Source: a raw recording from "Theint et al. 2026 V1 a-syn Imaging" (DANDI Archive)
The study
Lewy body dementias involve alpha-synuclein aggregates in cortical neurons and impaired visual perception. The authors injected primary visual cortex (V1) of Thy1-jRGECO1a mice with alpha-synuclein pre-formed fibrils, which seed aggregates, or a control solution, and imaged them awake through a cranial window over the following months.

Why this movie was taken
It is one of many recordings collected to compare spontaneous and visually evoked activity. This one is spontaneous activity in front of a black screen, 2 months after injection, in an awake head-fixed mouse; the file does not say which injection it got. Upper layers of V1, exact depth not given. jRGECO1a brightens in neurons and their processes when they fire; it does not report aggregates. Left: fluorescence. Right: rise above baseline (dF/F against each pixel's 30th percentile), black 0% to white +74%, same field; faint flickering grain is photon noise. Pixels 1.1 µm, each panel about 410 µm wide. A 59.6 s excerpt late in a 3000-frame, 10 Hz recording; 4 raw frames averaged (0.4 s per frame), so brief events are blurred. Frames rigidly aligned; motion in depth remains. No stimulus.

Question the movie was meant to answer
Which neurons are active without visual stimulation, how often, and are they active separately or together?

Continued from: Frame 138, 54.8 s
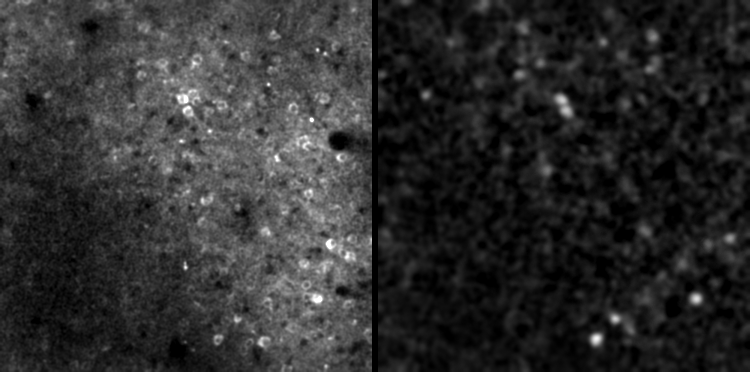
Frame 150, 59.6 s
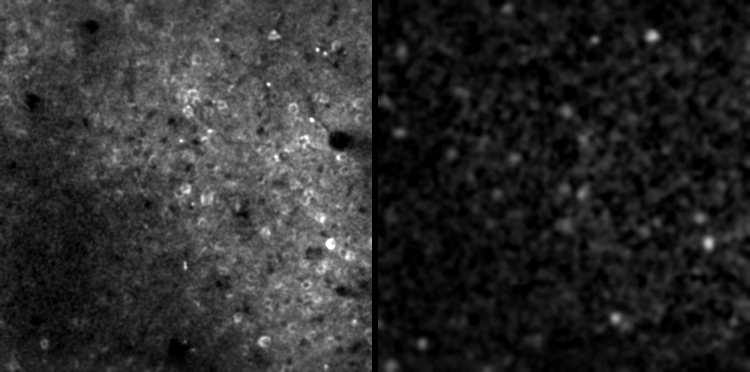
V1 ends as it has mostly behaved: a few neurons fire on their own timetables around a field-wide lull. The upper-centre pair and lower-right group from 54.8 s are quiet by 55.6 s. A central soma, one of the pair active at 17.6 s, brightens at 56.4 s, then neuropil collapses at 57.2 s while many rings persist and the compact specks hardly dim, suggesting waning input rather than reduced light collection.

The recovery begins at 57.6 s with a saturating burst in the upper neuron right of centre, its fourth strong event after 1.6, 10.0 and 27.6 s. At 58.0 s that cell is nearly cleared and the neuropil is at its highest of this interval with no other soma strongly active, so population-wide signal and strong firing can separate for a moment.

At 58.4 s the lower member of the upper-centre pair saturates without its partner: touching neighbours co-active once are not locked together. It stays strong to 59.2 s and is near baseline by 59.6 s, its ring visible throughout. A right-hand soma with a lasting ring, which also fired at 2.4, 10.8, 17.6, 37.2 and 49.6 s, fills in the same frame and is still strong at 59.6 s. Both must have kept spiking, because this sensor would otherwise fade within a frame or two. A top-right soma strengthens at 59.6 s, while a lower-centre signal returns with its profile, so focus may be responsible there.

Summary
Excitatory neurons in upper V1 keep firing without visual stimulation, probably driven by recurrent, thalamic and arousal-related input. Spiking admits calcium, jRGECO1a brightens the soma, and the signal fades quickly (half-decay 0.11–0.18 s in these mouse lines, PMC6181368), so most events last a single 0.4 s frame. Activity passed among small, changing sets of cells, separated by lulls. Probable bursts occurred in a right-hand neuron (0.8, 5.2, 43.2 s), a central neuron (6.4, 9.6, 17.6, 22.4 s) and an upper neuron (1.6, 10.0, 27.6–28.0, 57.6 s). Others stayed elevated longer, as in two lower-right cells (2.4–2.8 s), which means continued spiking. Groups of roughly seven to eleven cells brightened together at 8.0, 12.8, 16.4, 17.6, 20.0, 36.8, 44.4, 45.2 and 50.4 s. Neuropil rose and fell by about a tenth across the field, with lulls at 15.2, 18.4, 23.6–24.8, 28.4, 32.8, 49.2, 50.8–52.0 and 57.2 s. Inert bright specks did not dim in lulls, so these falls are mostly real losses of activity. Movement in depth is small but present, and makes weak onsets uncertain, especially at 16.4, 20.0, 25.2 and 50.4 s.

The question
The movie answers this partly. Active neurons are scattered through the field, most evident in its upper, central and right parts; the dim lower left is poorly sampled. Among roughly 140 sites that ever brightened clearly, about three are active in a typical frame and at most eleven, with two to three events per site in this minute. These figures depend on the threshold and omit silent cells. Cells fire both separately and together: most strong events involve one or a few cells, yet coincidences are clearly more common than if each cell kept its own pattern at independent times, and active counts rise with neuropil. Group membership mostly changes. Several cells recur, above all one lower-right neuron (2.4–3.2, 10.8–11.2, 17.6–18.0, 37.2–37.6, 49.6, 58.4–59.6 s). Touching or adjacent cells may fire together once and separately later (54.8 and 58.4 s). Nothing here shows an effect of synuclein.

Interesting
1. One set may recur: a right-of-centre neuron, lower-right cells and an upper-left cell brighten together at 0.0, 16.4, 25.2, 38.4 and 50.4 s, sharing more members than shuffled timing predicts. Recurring ensembles are known in spontaneous visual cortical activity (PMC8376248). But resting texture away from these cells also matches at several of these times, so a repeated small depth step could reveal them. Low confidence. Test with volumetric imaging and a static marker in the same cells.

2. Neuropil and strong somatic firing are linked but separable: they rise together overall, yet cells saturate at low neuropil at 50.4 s, and neuropil is high at 58.0 s with hardly any soma strongly active. Because specks hold their brightness, light collection or blood absorption cannot explain the lulls. Neuropil may track axonal and dendritic activity linked to arousal. Moderate confidence in the separation, low in its cause. Record pupil, running and local field potential.

3. Some somata fill during activity and return to rings, and in unsaturated cells the centre gains about as much signal as the rim. Calcium signals may reach sensor in the nucleus, or bright cytoplasm above and below may blur in. Moderate confidence in the filling, low in its cause. Test with higher-resolution z-stacks and a nuclear-targeted indicator.

